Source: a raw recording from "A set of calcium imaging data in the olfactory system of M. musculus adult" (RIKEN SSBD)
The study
The authors use in vivo two-photon calcium imaging in the adult mouse olfactory system (sensory neuron cell bodies, their axon terminals in glomeruli, and mitral/tufted cells) to compare activity during nasal airflow and during odors.

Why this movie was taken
It is one of a series of short scans of the dorsal olfactory bulb in a living, anesthetized mouse, recording ongoing activity in mitral/tufted cell dendrites in glomeruli with GCaMP3 (brighter when calcium rises). No odor is listed, sniff times are unknown and no breathing trace is supplied. Both panels show the same 509 x 56 µm strip, 0.66 µm per displayed pixel (enlarged 3x). Top: fluorescence in gray, fixed contrast, lightly smoothed. Bottom: dF/F against the mean of the whole movie, with 5 µm blur: black no change, red +12%, yellow +32%, white +60% or more, blue -10%, cyan -20%. Because the baseline is the movie mean, colors show deviation from average, not from rest. 120 frames, 0.061 s apart, 0.0 to 7.3 s. No motion or bleaching correction; detector offset not subtracted. No label outlines individual glomeruli or cells.

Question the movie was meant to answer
Without a listed odor, does the calcium signal in mitral/tufted dendrites change over time, and if so where and with what timing?

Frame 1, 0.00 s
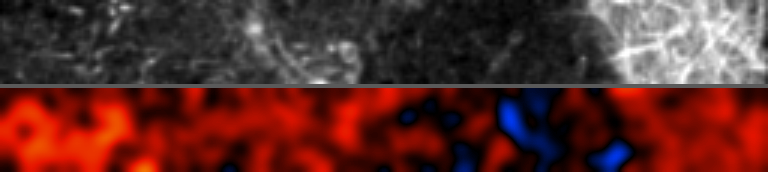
Mitral and tufted cells are the output neurons of the olfactory bulb. Each typically sends an apical dendrite into one glomerulus, where it branches into a tuft and receives glutamate from sensory axons that share one odorant receptor. External tufted cells amplify this input, while periglomerular and short-axon cells restrain it. Depolarization and spikes let calcium into the tuft, and GCaMP3 brightens, then dims with a lag because it releases calcium with a half-time near 130 ms at body temperature [PMC4630588]. Without a listed odor, tufts could still be driven by nasal airflow, since sensory neurons in other work respond to mechanical pressure [PMC8007577], or by residual odor or intrinsic bursting.

One densely labeled patch, which I call the dense tuft, is probably a single glomerulus filled by the tufts of several mitral and tufted cells, with thick dendrites dividing into fine neuropil. Elsewhere only sparse processes and a few beaded or looped profiles cross the plane, so glomerular borders there are uncertain.

The scan opens with calcium signal above its movie average in much of the tissue: about 10% in the sparse neuropil farthest from the dense tuft, with spots at 15-20%, and about 7% within the tuft. The weakly labeled gap beside it sits near average, where noise dominates. This could be a shared transient already under way, or early fluorescence before bleaching; one frame cannot separate them.

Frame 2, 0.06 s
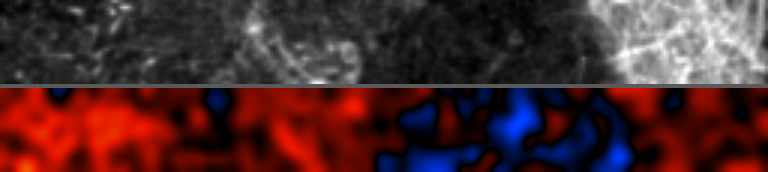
The dense tuft's calcium signal slips from about 7% above its movie average to roughly 3%, while the sparse neuropil farthest from it barely falls, from about 10% to 9%. The tuft is bright and the dimming is spread across most of it, so photon noise alone is an unlikely cause. Its dendrites keep their arrangement, which argues against a large focus shift, though not a small one.

If this is calcium, the tuft is probably past its peak, with extrusion and buffering outpacing entry. GCaMP3 at body temperature should lose about a quarter of its elevation in 61 ms, so a step of 3-4% needs a resting level only some 5-8% below the movie average, which is plausible. The sparse neuropil's persistence would then suggest that different glomeruli follow different time courses.

The weakly labeled gap also slips, to about 1% below average, which could be noise or a shared brightness change. One step does not yet establish a decline, and bleaching remains possible.

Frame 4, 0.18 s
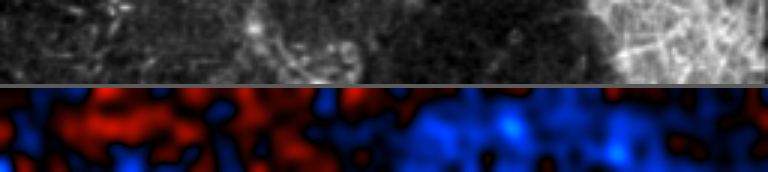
Calcium signal now appears to be falling across the whole strip, not only in the dense tuft. The tuft crosses its movie average by 0.12 s and ends about 2% below it. The sparse neuropil farthest away drops from about 9% above average to 1%, with patches below average, and the weakly labeled gap falls to about 4% below, with spots near 10%. Each region dims over successive frames while its dendrites hold their shape, so this is a sustained trend rather than flicker.

The sparse neuropil's earlier persistence therefore looks more like an offset or short delay than an independent time course. A common decline would fit many glomeruli losing a shared drive, perhaps sensory input tied to airflow, as calcium is cleared and GCaMP3 unbinds it. The tuft's total fall of about 9% in 0.18 s is within what this indicator allows. However, dimming even in the poorly labeled gap also fits out-of-focus neuropil signal, rapid initial bleaching, or a small focus or laser change. Later recovery would argue against bleaching alone.

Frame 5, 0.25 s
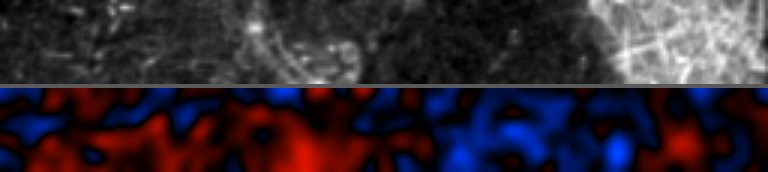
The shared fall in calcium signal has stalled, at least for this 61 ms step. The dense tuft returns to about its movie average, with one patch of its neuropil several percent above it and a patch at its border still about 10% below. The weakly labeled gap stays below average but less deeply, and the sparse neuropil holds a few percent above. Around the thick process and looped profile, the signal reaches roughly 10% above average.

Calcium entry may again be balancing clearance, as expected if weak synaptic drive continues. The patch in the tuft could be local dendritic calcium, but tuft branches in one glomerulus share input and are electrically coupled in other work, so a wider rise would be more convincing. These patches shift between frames and are no larger than the flicker, so I would not call them responses. Bleaching alone would not brighten tissue, yet so small a rebound does not exclude it as the cause of the earlier fall.

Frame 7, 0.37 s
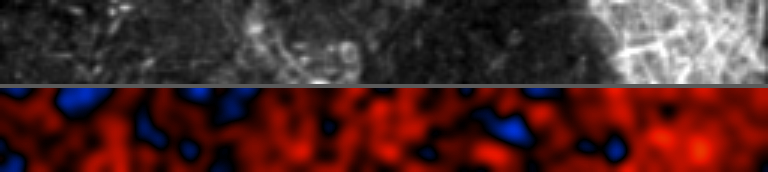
Calcium in the dense tuft now seems to be climbing again. Nearly the whole tuft rises from its movie average to roughly 4% above by 0.31 s, then to about 7%, with patches near 15%. So wide a rise over two successive steps fits dendrites of one glomerulus sharing a renewed excitatory drive, and it is more convincing than the isolated patch at 0.25 s. Bleaching alone can no longer explain the earlier fall.

The weakly labeled gap follows almost in step, from about 2% below average to 4% above, while the sparse neuropil farthest away gains only a percent or two and stays patchy. Out-of-focus fluorescence from neighboring dendrites probably adds to the gap's signal, since few processes there could generate it.

The tuft has now been high at 0.00 s and again at 0.37 s. That spacing suits breathing, which runs at 2-4 Hz in anesthetized rodents and paces sensory-neuron and mitral/tufted activity even without odor in other work [PMC7378796]. Without a breathing trace the link is a guess. Breathing can also move tissue, but the tuft's dendrites shift by only about 0.3 µm here, so any motion is small; a slight focus change remains possible.

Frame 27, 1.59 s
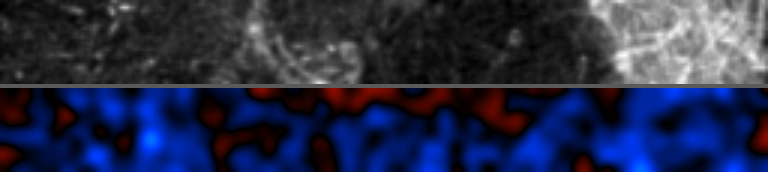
The dense tuft is cycling rather than holding a response. Its calcium signal peaks 4-6% above the movie average at 0.61, 1.04 and 1.41 s and dips between, to about 1% below at 1.23-1.29 s and about 4% below by 1.59 s. With the earlier peak at 0.37 s, cycles last roughly 0.25-0.43 s, so breathing-paced sensory input is a good candidate. GCaMP3 releases half its calcium in about 130 ms at body temperature, so it would blunt such a rhythm but still show it. The tuft brightens as a whole and its branches look no sharper at bright moments than at dim ones, and they stay in place to within a fraction of a micrometer. Movement through focus therefore looks less likely than rhythmic calcium entry, though small axial motion cannot be ruled out.

Between the farthest neuropil and the thick process, the sparse neuropil rises separately to about 6% above average at 1.10 s and fades over about 0.3 s, outlasting the tuft's own dip. That fits a small local calcium transient with indicator decay.

The farthest neuropil, about 10% above average at the start, now lies a few percent below. That loss fits an opening transient that has ended, early bleaching, or both.

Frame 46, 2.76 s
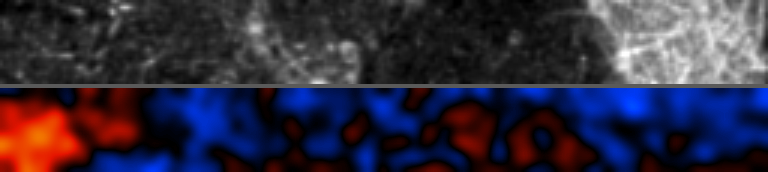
Calcium appears to be rising locally in the sparse neuropil farthest from the dense tuft. This patch lay near or below its movie average until 2.64 s, began to brighten in part at 2.70 s, and now averages about 13% above average, up to 20% in its core, across about 50 µm, cut off by the edge of the scan. The dense tuft is about 3% below average, having kept its rhythm with peaks at 1.78, 2.15 and 2.52 s. A tissue-wide movement or laser change would therefore not easily explain the patch, and its nearby bright profiles stay in place.

Its size is compatible with part of one glomerulus, so a few tufts may be receiving a burst of sensory input or firing with external tufted cells. GCaMP3 can brighten this quickly but should take a few hundred milliseconds to fade, so persistence is the test; a smaller patch nearby at 2.52-2.58 s had faded by 2.64 s.

The neuropil next to the thick process, and the gap, also rose by about 5% at 2.15-2.21 s and stayed raised until about 2.5 s while the tuft kept dipping. Sparse neuropil thus follows slower local changes that the dense tuft does not share.

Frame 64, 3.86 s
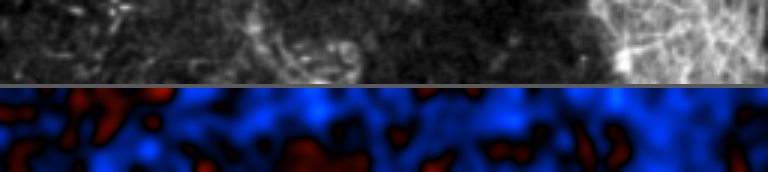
The calcium rise in the farthest sparse neuropil has run its course as a transient. The patch peaks near 15% above its movie average at 2.82 s, then decays to about half by 3.0 s and near average by 3.13 s, falling below by 3.50 s. A fast onset and a decay constant of roughly 0.3 s are what GCaMP3 gives after a brief burst of calcium entry. Both bright and dim pixels of the patch brightened by a similar fraction, and the tissue there moved less than half a micrometer, so profiles sliding through focus are an unlikely cause. A weaker rise in the same place reaches about 8% at 3.68 s and is gone by 3.86 s. Recurrence in one place suggests that a few tufts are driven repeatedly, by sensory input or external tufted bursts.

The neuropil beside the thick process makes its own transient, about 8% above average at 3.37 s, while the edge patch is not raised. Different stretches of neuropil thus act separately.

The dense tuft keeps cycling, with peaks of about 4-5% at 2.94, 3.25 and 3.62 s and a dip to about 5% below at 3.80-3.86 s. That steady pace again fits breathing-linked input.

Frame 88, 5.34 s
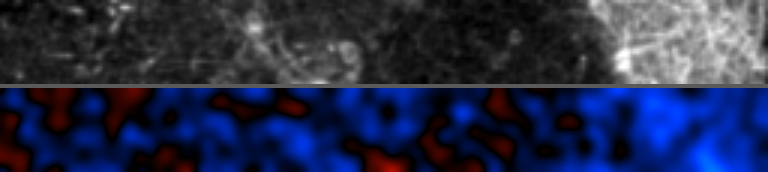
The dense tuft's calcium signal keeps its rhythm while its average level sinks. It peaks at 3.99, 4.36, 4.72 and 5.15 s, about 0.4 s apart, within the breathing range of anesthetized rodents [PMC7378796]. The peaks fall from about 5% above the movie average to 1% below, and the dips deepen from about 2% below at 4.23 s to 6-7% below at 4.60, 4.97 and 5.34 s. Each swing still spans about 5-9%, so the cycle itself weakens little. The sinking mean could reflect less tonic drive, slow bleaching or focus drift. The falls remain within what GCaMP3 permits, because the indicator only needs to relax part of the way toward rest between breaths, and the branches hold their places, so rhythmic calcium remains the better reading over motion.

The sparse neuropil farthest away shows no renewed burst after a small rise at 3.99 s and lies mostly 2-4% below average from 4.5 to 5.1 s. Its quiet shows that its transients are intermittent, whereas the tuft's rhythm continues almost every cycle.

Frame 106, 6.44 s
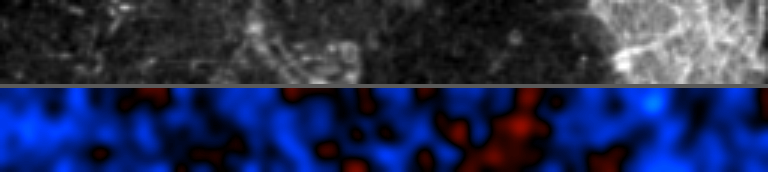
The sparse neuropil is active again, in two places in turn. The farthest patch, which flared at 2.82 s, rises to about 8% above its movie average by 5.58 s and fades over the next 0.25 s. A broader stretch of about 100 µm, reaching the thick process, then rises to about 9-10% by 5.95 s and takes about 0.2 s to halve, as the farthest patch brightens once more, to about 6%, at 6.01 s. Fast onset, slower decay and confinement to one stretch fit local calcium entry in a few tufts, and the repeats strengthen the 2.76 s reading.

The dense tuft goes on cycling, with peaks 2-4% above average at 5.46, 5.89 and 6.26 s and dips of about 4% at 5.71 and 6.07-6.13 s. The broad neuropil rise begins as the tuft nears its 5.89 s peak and is still decaying through the tuft's next dip, so the two look out of step at 6.07-6.13 s without the neuropil truly leading.

The poorly labeled gap brightens to about 5% with the tuft at 6.26 s; with few dendrites of its own, it probably collects out-of-focus fluorescence. By 6.44 s most tissue is 5-7% below average, except near the gap.

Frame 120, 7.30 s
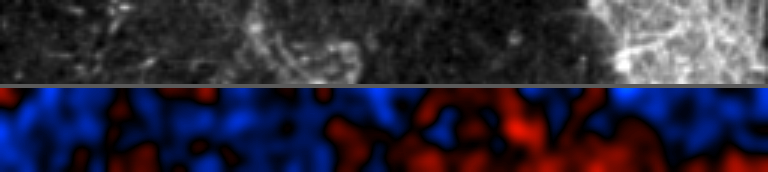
The dense tuft ends the scan still cycling. Its calcium signal peaks about 4% above the movie average at 6.63 s and 5-6% at 6.99-7.06 s, with dips of about 4% below at 6.87 and 7.24 s. The peaks have recovered from the low point at 5.15 s, so neither bleaching nor a steady loss of drive explains that earlier sag. At 7.12 s the tuft's far side dims before the side near the gap, and at 7.30 s one edge is rising again while the other is still low. The strip is scanned line by line over 61 ms, so the later lines probably caught the next upswing. The fall from 7.06 to 7.18 s is about 8%, quick for GCaMP3 but possible if rest lies well below this level; some breathing motion may add to it.

The poorly labeled gap brightens to about 5% above average at 7.06 s and settles to 1-2% above, whereas the farthest neuropil, high at the start, stays 3-6% below with no new transient. Uniform bleaching cannot produce these opposite shifts. Slow focus drift could, as could different activity in each region.

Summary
Mitral and tufted cells receive odorant-receptor-specific sensory input through dendritic tufts in glomeruli, where external tufted cells amplify it and local interneurons restrain it. GCaMP3 reports the resulting calcium entry, losing half its bound calcium in about 130 ms at body temperature [PMC4630588]. Here one densely labeled patch, probably a single glomerulus, cycled throughout the scan: about 20 peaks, 0.37 s apart on average (2.7 Hz), each swing about 4-10% from peak to dip around a slowly wandering mean. The branches moved by less than 1 µm in plane and were equally sharp at peaks and dips.

The sparse neuropil did something different. It started about 10% above its movie average and dropped within 0.2 s. It then produced local transients: in the patch farthest from the tuft at 2.82 s (15%), 3.68, 5.58 and 6.01 s (6-8%), and between there and the thick process at 1.10, 2.21, 3.37 and 5.95 s (6-10%). The largest rose within about 0.1 s and decayed with a time constant of about 0.3 s. The poorly labeled gap drifted up by about 2% while the farthest patch drifted down.

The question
Yes, the signal changes without a listed odor, in two main ways. The dense tuft follows a steady 2.7 Hz rhythm, shared by a small pocket of the sparse neuropil about 60 µm wide and more weakly by other tissue. Two other scans of the series show the same 2.7 Hz in their labeled regions, and in one of them the dim tissue is flat while a glomerulus cycles, so neither laser fluctuation nor a uniform change across the field explains it. The rate matches breathing under anesthesia, and tufted cells in other work lock to sniffs without odor [PMC7378796], so airflow-driven input is the likeliest cause. Without a breathing trace the movie cannot show this directly, nor exclude some axial motion. Second, the sparse neuropil gives intermittent local transients whose onset and decay suit GCaMP3. The opening decline is less certain: even dim tissue in another scan starts a few percent high, so part of it may be bleaching.

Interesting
1. The dense tuft's swings keep the same fine contrast and brighten thick branches and fine neuropil by the same fraction, about 8% between averaged peaks and dips. This favors calcium over focus change. Confidence is moderate. Imaging with a calcium-insensitive red label and a breathing trace, then naris occlusion, would test airflow drive.

2. Neighboring stretches of sparse neuropil fire separately: the edge patch at 2.82 s and the stretch beside the thick process at 3.37 s, each without the other. A few tufts could be bursting with external tufted cells or receiving intermittent sensory input. Confidence is moderate that these are local calcium events and low for their cause. Glutamate-receptor blockers would separate sensory from intrinsic bursting.

3. Seven of the eight transients peak shortly after a tuft peak, within about 0.12 s, as if breaths gate when they occur. Confidence is low, because there are few events and the rhythm itself leaks into the neuropil. Many breaths recorded with respiration would test it.

